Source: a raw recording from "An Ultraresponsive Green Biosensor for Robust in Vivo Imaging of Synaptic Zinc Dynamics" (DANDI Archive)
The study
Many cortical synapses release zinc together with glutamate. The authors test whether hpGRISZ, a genetically encoded green zinc sensor, can report sound-evoked synaptic zinc in mouse auditory cortex in vivo. They use two-photon imaging, and wide-field imaging before and after infusion of the extracellular zinc chelator ZX1 or of ACSF as a control.

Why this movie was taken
It is one of several mice in the wide-field set, here a ZX1 case. Mouse SY0505 (female, PV-Cre, P53) had AAV carrying the sensor injected into right auditory cortex; neurons express it and brighten with extracellular zinc. Top row: before ZX1 (24 trials). Bottom row: after (26 trials, starting 129 min after the top row's ended). Left: fluorescence, with separate contrast per row. Right: dF/F against the 1 s before the sound, smoothed, mid-grey none, white +0.78%, black -0.78%. The clip runs 0 to 8.4 s, 0.1 s per frame; a 100 ms broadband sound (6-64 kHz, 60 or 70 dB pooled) starts at 1.5 s in both rows. Trial averaging hides single-trial variation. Bleaching, movement, stray light and blood flow are uncorrected. No scale is given.

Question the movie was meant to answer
Does fluorescence change around the sound, where and when, and do the rows before and after ZX1 differ or not?

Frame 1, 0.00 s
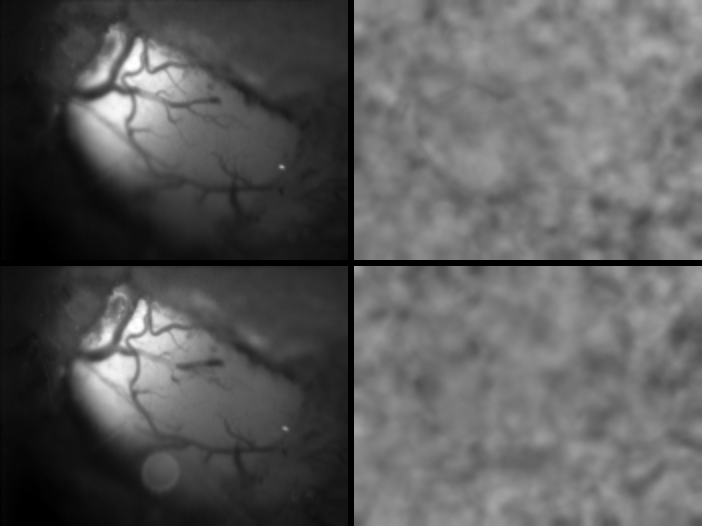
The filmed tissue is the right auditory cortex of a living mouse, whose neurons carry hpGRISZ, a sensor that brightens when zinc rises outside the cell. From other work, many cortical glutamatergic terminals load zinc into vesicles through the transporter ZnT3 and release it with glutamate; the zinc then inhibits NMDA receptors and can potentiate AMPA receptors [PMC10514716]. Sound should drive thalamic and then intracortical inputs. Intracortical terminals are a major zinc source, and some auditory thalamic neurons also release zinc in layer 1 [PMC10256168], the layer nearest the camera. ZX1 binds extracellular zinc, so a true zinc signal should shrink after infusion. Chelation also changes firing, however: with loud tones it raised pooled calcium responses of auditory cortex but lowered those of principal neurons [PMC5876454], so intrinsic and blood signals could change too.

The sound is still 1.5 s away, and the cortex is at rest. Fluorescence is strongest in one part of the exposed cortex, probably reflecting sensor expression plus uneven illumination, and surface vessels stand out dark because haemoglobin absorbs light. The dF/F maps hold only weak, patchy fluctuations around zero in both rows, with no coherent active region. Some fine vessels look less distinct after ZX1, which may mean altered perfusion, tissue surface or focus. Allowing for the separate contrast, the brightest cortex is about 8% dimmer after ZX1, a shift like those after ACSF in other mice, so it does not show a loss of resting zinc.

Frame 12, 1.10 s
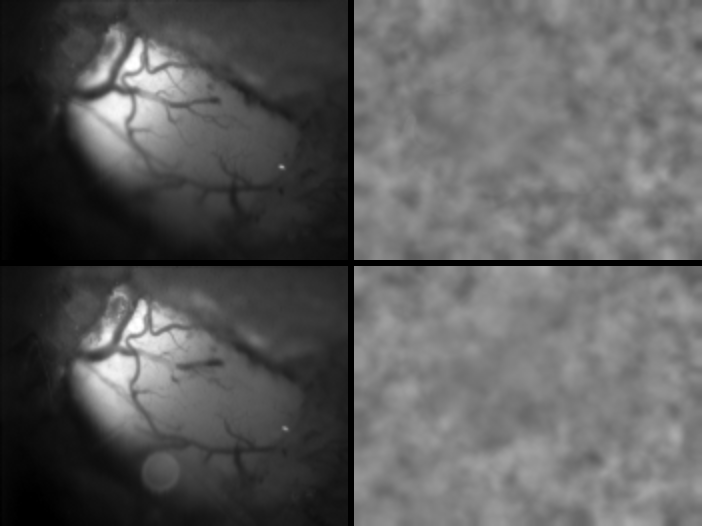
The auditory cortex is still unstimulated, and the trial-averaged sensor signal shows no sustained change in extracellular zinc before or after ZX1. The faint paler patch noted before ZX1 does not persist, and a similarly weak central one after ZX1 at about 0.2 s also fades, which favours noise or small spontaneous or blood-volume fluctuations over a local zinc rise.

The flicker is finer and stronger over the dim surroundings than over the brightly fluorescing cortex, as expected when few photons make dF/F noisy. The surface vessels keep their positions and calibre, so neither gross movement nor obvious dilation is under way.

Ongoing synaptic activity probably continues, but averaging cancels whatever is not locked to the sound. Since 0.5 s the maps have also been inside their own reference second, so their average is held near zero and they cannot show whether ZX1 changed tonic zinc.

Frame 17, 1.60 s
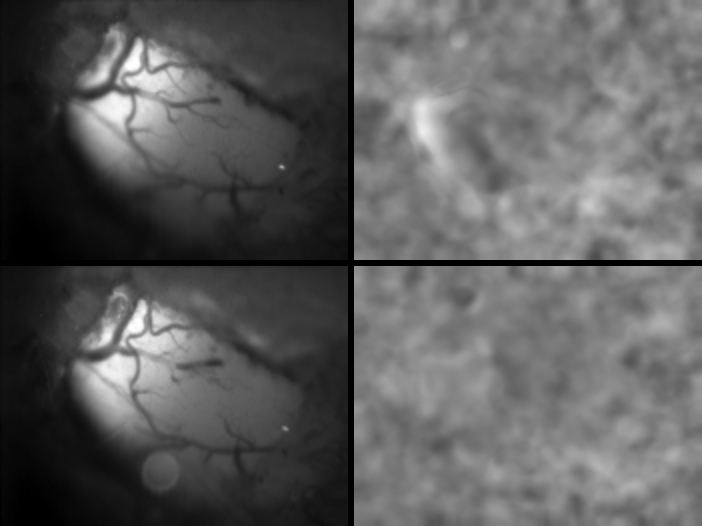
The cortex shows its first change locked to the sound, but tissue movement explains it at least as well as zinc release. Before ZX1, a pale band appears at sound onset along the outer margin of the brightest cortex; by 1.6 s it is stronger and longer, with a darker band just inside it.

Synaptic zinc could rise this fast, and dilation of vessels is usually slower. Yet the band follows a steep fall in fluorescence, its dark partner lies where brightness falls again near a descending vessel, and faint lines trace a large vessel. That pairing is what a slight shift of the bright tissue toward its margin would give, perhaps from a sound-triggered twitch; in other head-fixed mice, sounds evoke startle-like movements within 50 ms [PMC9905016]. A zinc rise could still be mixed in.

After ZX1, a faint trace of the same pattern appears in the onset frame, well under half as strong, and by 1.6 s only faint patches and a small dark spot beside the vessels remain. The mouse probably still twitches to the sound but moves less two hours later, so the weaker band need not mean chelation.

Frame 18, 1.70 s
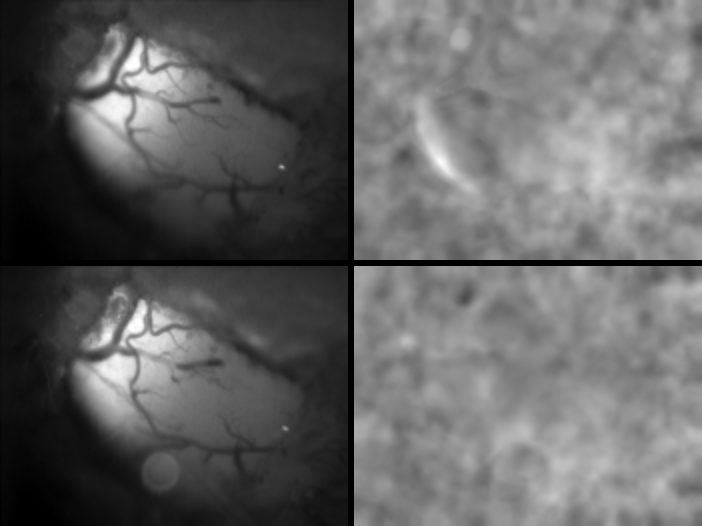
Before ZX1, the cortex begins a second, different change that fits synaptic zinc release better: a broad, faint brightening, about 0.28%, across the more evenly fluorescing cortex away from the bright margin and on both sides of the lower horizontal vessel. A small pale patch near its lower edge at 1.6 s may have been its start. It crosses fine vessels without tracing them, so movement explains it less well, and 0.2 s after sound onset is early for vessel dilation. Intracortical and perhaps layer 1 thalamic terminals probably release zinc here. Flavoprotein autofluorescence, which rises with neuronal metabolism, is a serious alternative, because in mouse auditory cortex it also appears 0.2 to 0.3 s after sound onset [PMC3714279]. The change is still weak and must persist to count.

The marginal band instead narrows to a thin crescent along the steep edge and its dark partner fades, as expected if the tissue is still shifting or settling back.

After ZX1, a patchier paling of about half that size begins in the same frame and lies lower in the field, with a faint ring outlining the round surface object, suggesting slight movement or refocusing there too. The cortex therefore still responds to the sound; the smaller size favours chelation but does not establish it.

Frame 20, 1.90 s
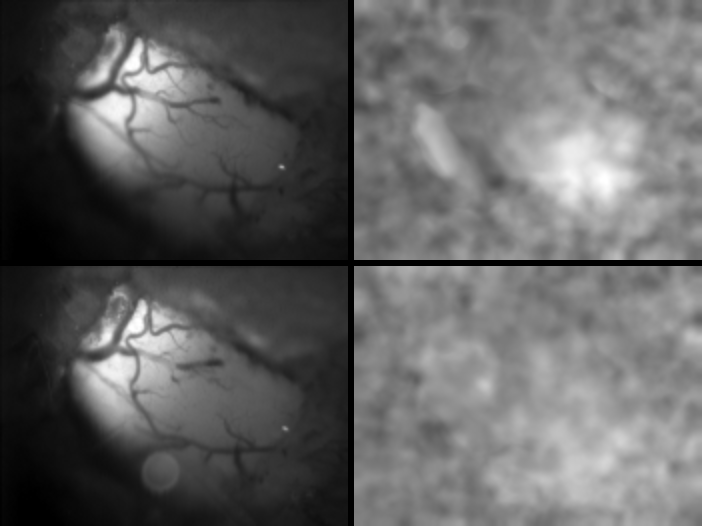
Before ZX1, the auditory cortex now gives a clear response that fits synaptic zinc release. The faint brightening of 1.7 s strengthens in each frame into a coherent patch, averaging about 0.44% and nearing the +0.78% limit at its brightest points, centred over the small branching vessels and extending faintly below the lower horizontal vessel. The steady growth in one place rules out flicker. An early rise in blood volume would absorb light and darken the tissue, so it does not explain the gain.

The rise continues 0.3 s after the sound ended. Sustained intracortical firing, zinc lingering outside cells or slow sensor kinetics could each produce this lag; flavoprotein autofluorescence remains possible.

The marginal crescent changes differently, widening into a duller, sharp-edged strip, which still suggests tissue movement.

After ZX1, the cortex gives a real but smaller and more diffuse response, about 0.25% over the same core and centred slightly lower; below the lower vessel it is as large as before. Partial chelation could explain this, with unbound zinc or autofluorescence remaining, but a weaker cortical response two hours later could too.

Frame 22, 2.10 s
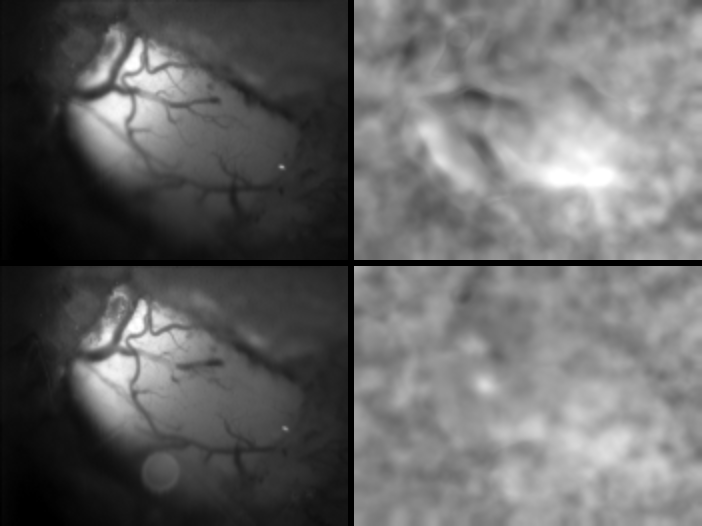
Before ZX1, the auditory cortex's response is still growing 0.6 s after sound onset, though its shape is now mixed with vessel-linked changes. The core averages about 0.53% and the bright area keeps enlarging, so release, or zinc binding to the sensor, still outpaces clearance. Flavoprotein responses also peak about 0.6 s after sound onset [PMC3714279], so this timing does not separate the two. The brightest part becomes a saturated band hugging the lower horizontal vessel, with a pale streak beside that vessel's descending branch.

Dark traces also strengthen along the large upper vessel and the descending one. Early dilation could darken vessels as haemoglobin absorbs more light. However, pale lines border these traces, and the bright margin sharpens again, so a small tissue shift probably contributes. The same shift would brighten the lower vessel's edge, so the band's intensity should not be read as zinc alone.

After ZX1, the cortex has reached a plateau of about 0.31% over the same core, a little over half the response before ZX1, without a saturated band. A small bright spot by the descending vessel strengthens, probably from vascular or movement effects. Weaker movement here also complicates crediting the whole difference to chelation.

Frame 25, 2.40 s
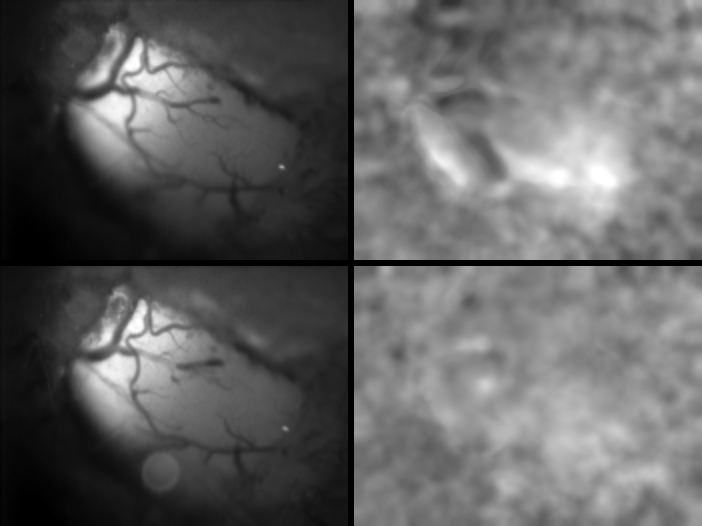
Before ZX1, the auditory cortex's response peaks at about 0.56% at 2.2 s, 0.7 s after sound onset, and then begins to ease, averaging about 0.46% by 2.4 s. The peak itself is slightly underestimated because part of the core reaches the limit. The marginal band peaks at 2.3 s, when the bright strip along the lower vessel is less intense, yet the broad patch stays. That separation supports a tissue response beneath the movement, probably zinc still outside cells or slowly leaving the sensor, with flavoprotein autofluorescence not excluded.

By 2.4 s the core splits where the small branches join the lower vessel, while the descending and upper vessels remain dark and the tissue around the large upper vessel begins to darken too. Dilation is plausible 0.9 s after onset, and added haemoglobin could mask fluorescence there, but the strong marginal band shows that displacement persists.

After ZX1, the cortex holds its smaller, diffuse response to 2.3 s and eases to about 0.26% by 2.4 s, while the spot by the descending vessel fades. The two responses have nearly the same timing so far and differ mainly in size, which fits partial chelation, though weaker movement still confounds it.

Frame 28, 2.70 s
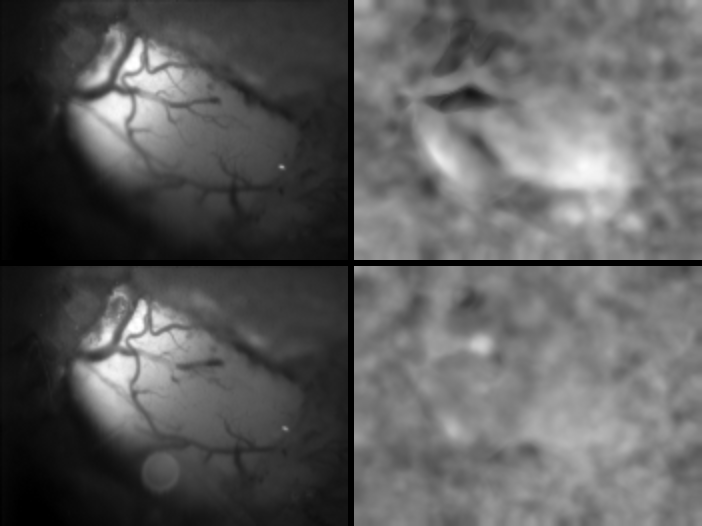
Before ZX1, the auditory cortex still holds about two-thirds of its peak response 1.2 s after onset, about 0.37% against 0.56% at 2.2 s, while vascular change probably now cuts into it. The split core I noted at 2.4 s rejoins by 2.5 s, so it was not lasting masking by the small branches. By 2.7 s the brightening is a single, slightly softer dome centred above the lower vessel rather than hugging it. Slow zinc clearance or sensor unbinding, or a slower flavoprotein signal, could sustain this.

The large upper vessel darkens further, and so does a wide patch of tissue around and beyond it, to about -0.3%, while the marginal band eases and the dark band beside the descending vessel narrows. In mouse auditory cortex, haemodynamic responses follow sound onset by about 1.2 s [PMC3714279]. Dilation and added haemoglobin therefore look likelier there, although the pale rim shows that displacement contributes.

After ZX1, the cortex's response has fallen to about 0.18%, half of that before ZX1. A pale arc along the outer margin at 2.5 s and a bright spot at the upper vessel junction suggest that tissue movement or vascular change persists after chelation, though weaker.

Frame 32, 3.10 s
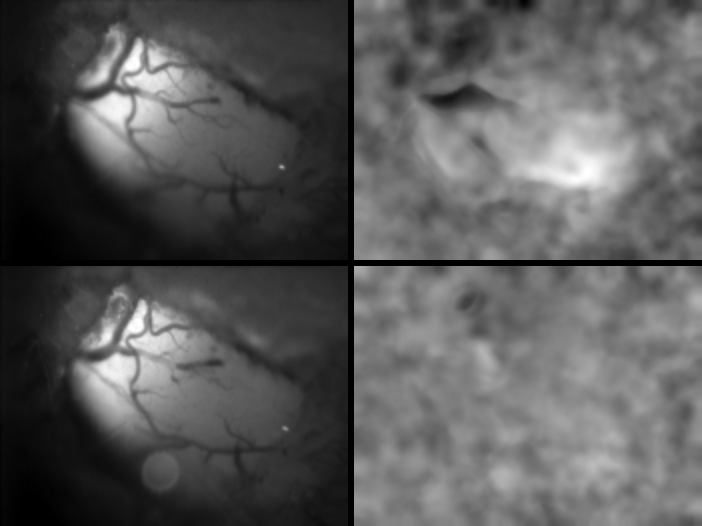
Before ZX1, the auditory cortex keeps its response 1.6 s after sound onset. It averages about 0.34% from 2.8 to 3.0 s and 0.40% at 3.1 s, with its brightest points near the limit. The movement-linked bright marginal band fades to a thin outline by 3.1 s and the dark band beside the descending vessel shrinks to a small remnant. This separation favours a tissue source for the core: zinc lingering outside cells or leaving the sensor slowly, or flavoprotein autofluorescence.

The dome I described at 2.7 s was not a lasting change, because the core is again strongest along the lower vessel. That sharp lower edge probably still carries some vascular or displacement effect. Darkening of the large upper vessel and the tissue around it is deepest at 2.8 to 2.9 s, about -0.4%, and persists as the margin fades, which strengthens the case for dilation and added haemoglobin there.

After ZX1, the junction spot fades and the cortex's response shrinks to about 0.1%, barely above background, so it ends earlier than before ZX1. Less zinc to clear would predict a smaller response and perhaps a shorter one, but a weaker cortical response could also produce this.

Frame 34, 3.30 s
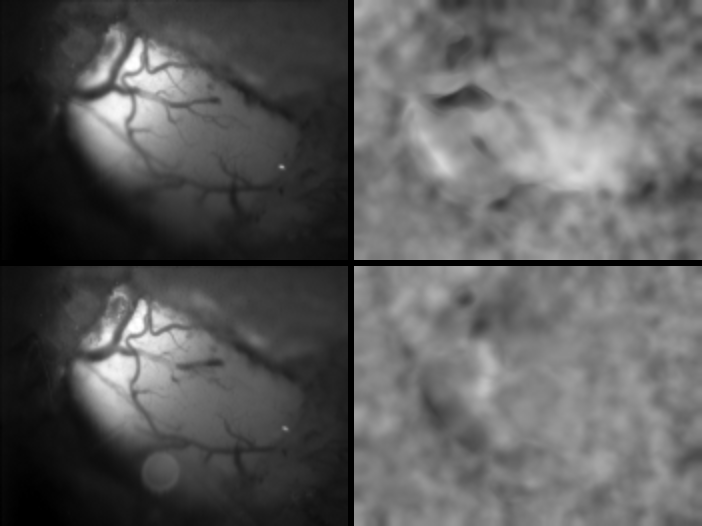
Before ZX1, the auditory cortex's response weakens 1.8 s after sound onset. At 3.2 s the brightening is broad and extends along the lower vessel, still averaging about 0.40%, but its core has left the limit, and by 3.3 s the whole patch is softer-edged and has dropped to about 0.31%. Clearance of zinc or its release from the sensor could cause this, as could added haemoglobin absorbing more light or fading flavoprotein autofluorescence. Smaller dips at 2.5 s and 2.8 s partly recovered, so this one must last before it counts as the final decay.

The movement I described as fading at 3.1 s had only paused, because the marginal band returns by 3.3 s. A dark spot also forms near where the descending and lower vessels meet, while the large upper vessel stays dark but less deeply than at 2.9 s.

After ZX1, the outer margin darkens and the descending vessel's upper part pales, the reverse of the pattern before ZX1. The tissue is probably shifting the opposite way, and no comparable core accompanies it. Movement therefore does not by itself generate the broad response, although the shifts differ in direction and size.

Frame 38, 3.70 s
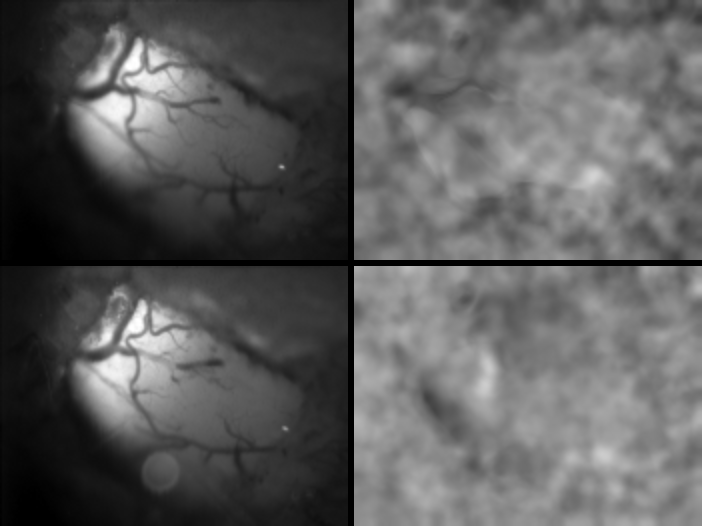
Before ZX1, the auditory cortex is now losing its sound response: the weakening seen at 3.3 s has lasted. The broad brightening falls to about 0.22% by 3.4 s and 0.14% by 3.7 s, 2.2 s after onset, with brief unevenness along the lower vessel and a small pale patch remaining above it. Zinc clearance by diffusion and uptake, with zinc leaving the sensor, probably explains this, but fading flavoprotein autofluorescence or haemoglobin absorption could contribute.

The darkening of the large upper vessel and its surroundings fades gradually over these frames rather than in one step, leaving a thin line along the vessel and a weak, diffuse shadow by 3.7 s. A course this slow fits a blood-volume rise subsiding, while the thin line is more likely displacement.

After ZX1, the dark outer margin and pale upper descending vessel persist as a pair, suggesting a sustained small shift or a local vascular change. The cortex there averages only about 0.1%, and by 3.7 s the two rows hardly differ, so the difference between them was confined to the sound response itself.

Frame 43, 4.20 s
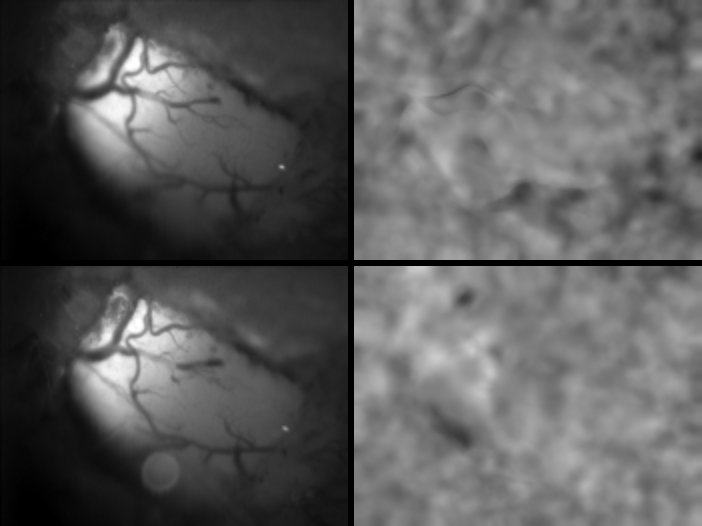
Before ZX1, the auditory cortex has lost its sound response by 4.2 s, 2.7 s after onset. The small patch left at 3.7 s stretches into a weak strip above the lower vessel at 3.8 s, then dissolves; a faint, uneven paling of about 0.1% holds to 4.1 s and is gone at 4.2 s. Zinc that was released has probably been cleared and has left the sensor, though fading flavoprotein autofluorescence or added haemoglobin absorption could shape the same fall. The darkening around the large upper vessel has eased to about -0.1%, and the dimmer tissue beside the cortex is darker by a similar amount, so a small blood-volume or baseline change may remain.

At 4.1 s a thin pale outline traces both the outer margin and the lower vessel, then weakens as dark patches form along that vessel at 4.2 s. Such fast, edge-bound changes suggest displacement or refocusing more than dilation or renewed zinc release.

After ZX1, the dark margin persists and the paling beside the descending vessel spreads toward the upper vessels, probably a slow tissue shift or vascular change. With the response before ZX1 gone, the rows no longer test chelation well.

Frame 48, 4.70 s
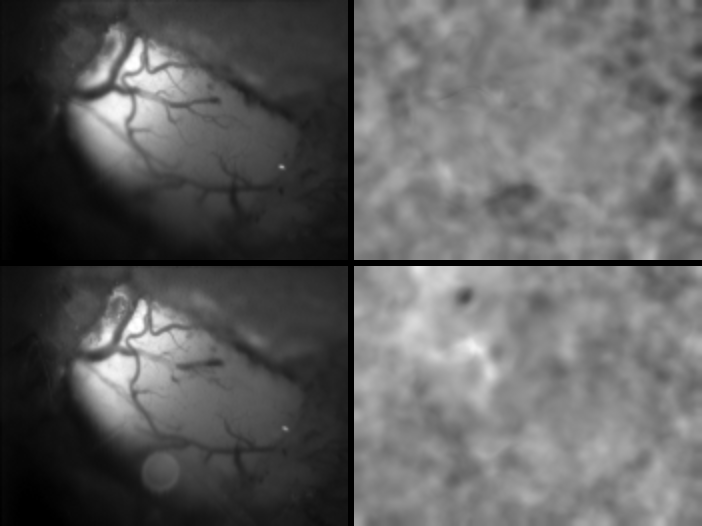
Before ZX1, the auditory cortex has essentially returned to its pre-sound level by 4.7 s, 3.2 s after onset. The faint paling that remained is no longer distinguishable from flicker, so any zinc released by the sound has probably been cleared and has left the sensor. Darkening near the junction of the descending and lower vessels varies in shape but recurs throughout. Added haemoglobin there is therefore more plausible than my displacement-weighted reading at 4.2 s, although the upper vessel's trace still comes and goes with small shifts.

After ZX1, the tissue around the upper vessel junction stays pale and brightens further by 4.7 s, while the dark outer margin fluctuates and then vanishes. That separation weakens my idea of one sustained shift. Less blood in those vessels would reduce absorption and could explain the paling, but local refocusing could too. Its growth long after the sound and its vessel-linked location make renewed synaptic zinc release unlikely.

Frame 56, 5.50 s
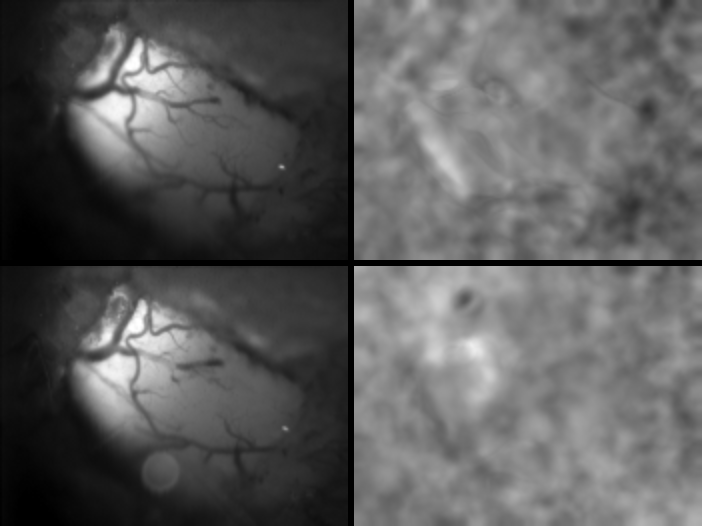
Before ZX1, the auditory cortex stays near its pre-sound level 4 s after onset, with no second broad brightening, so there is no sign of renewed zinc release. The tissue still moves: the marginal band flickers, then sharpens into a pale strip within 0.1 s at 5.5 s, as fine outlines appear along small vessels. This strip returns without the central patch, which is further evidence that such displacement alone did not make the earlier response. The darkening near the junction of the descending and lower vessels shrinks and nearly vanishes by 5.2 s, leaving only thin, changing traces afterward, so my 4.7 s preference for added haemoglobin there was too strong.

After ZX1, the paling at the upper vessel junction peaks near 5.0 s, then dims to a softer arc along the upper descending vessel. This slow course fits a passing drop in local blood volume, though refocusing remains possible. The persistent dark spot nearby could be vascular or a sustained small shift.

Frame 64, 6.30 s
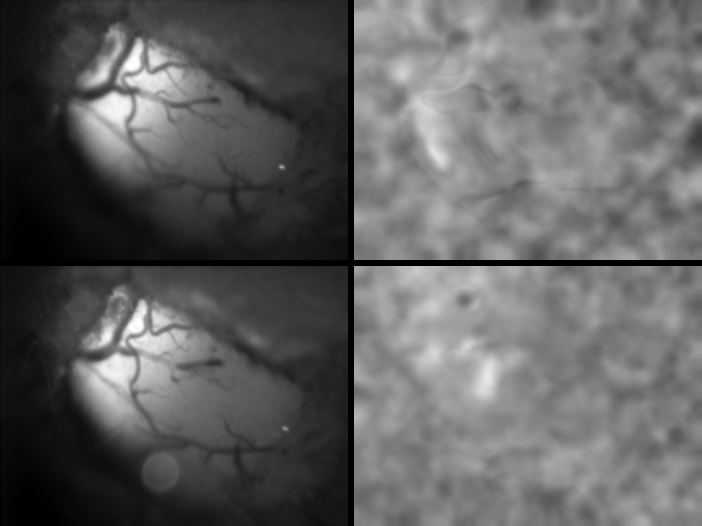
Before ZX1, the auditory cortex remains near its pre-sound level almost 5 s after onset, so no renewed zinc release is visible. The tissue has not settled. The marginal band shortens, dims and lengthens within a few frames while becoming brighter on average, so a slow shift toward the margin probably underlies the flicker, and thin outlines come and go along the vessels. A dark patch near the junction of the descending and lower vessels at 6.0 s is gone by 6.2 s, too brief for a slow change in vessel diameter, so displacement or refocusing is likelier.

After ZX1, the paling moves along the vessels: the upper vessel junction keeps dimming, to about 0.3%, while the upper descending vessel brightens to about 0.5% by 6.3 s. The passing drop in blood volume I proposed at 5.5 s may therefore be ending at the junction but not farther along. Lasting constriction or reduced blood in the descending vessel remains plausible, because haemoglobin would absorb less light, but refocusing is not excluded. The nearby dark spot keeps a pale partner at its edge, which favours a small shift over a vascular change.

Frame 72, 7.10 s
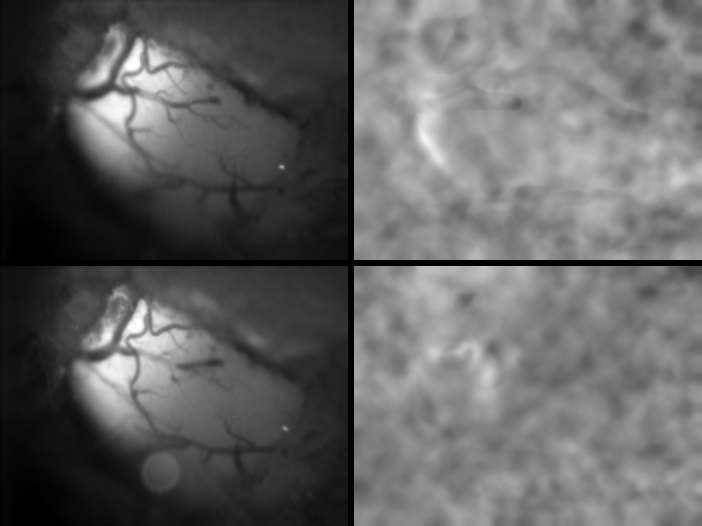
Before ZX1, the auditory cortex shows no focal zinc response 5.6 s after onset, but it pales slowly and faintly. The central cortex rises from about zero at 6.6 s to 0.2% at 7.1 s, more than its pre-sound flicker, and much of the rise is shared by the dimmer tissue beside it and below it. A rise that widespread fits lower blood absorption, slow refocusing or a drifting baseline better than synaptic release. It begins before the marginal crescent, which is almost absent at 7.0 s and sharp at 7.1 s with fine vessel outlines; brief displacement, perhaps from breathing or body movement, explains the crescent but not the slower paling.

After ZX1, the paling over the descending vessel is strongest near 6.4 s, holds through 6.8 s, then weakens to a thin arc joining it to the upper junction by 7.1 s. Blood volume there may be recovering, restoring haemoglobin absorption, but refocusing could do the same, and the fading must last to count. The nearby dark spot deepens around 6.6 to 6.7 s with little pale partner, then softens, so I leaned too firmly on a shift there; a local vascular change is again plausible. Neither change resembles a broad cortical zinc response.

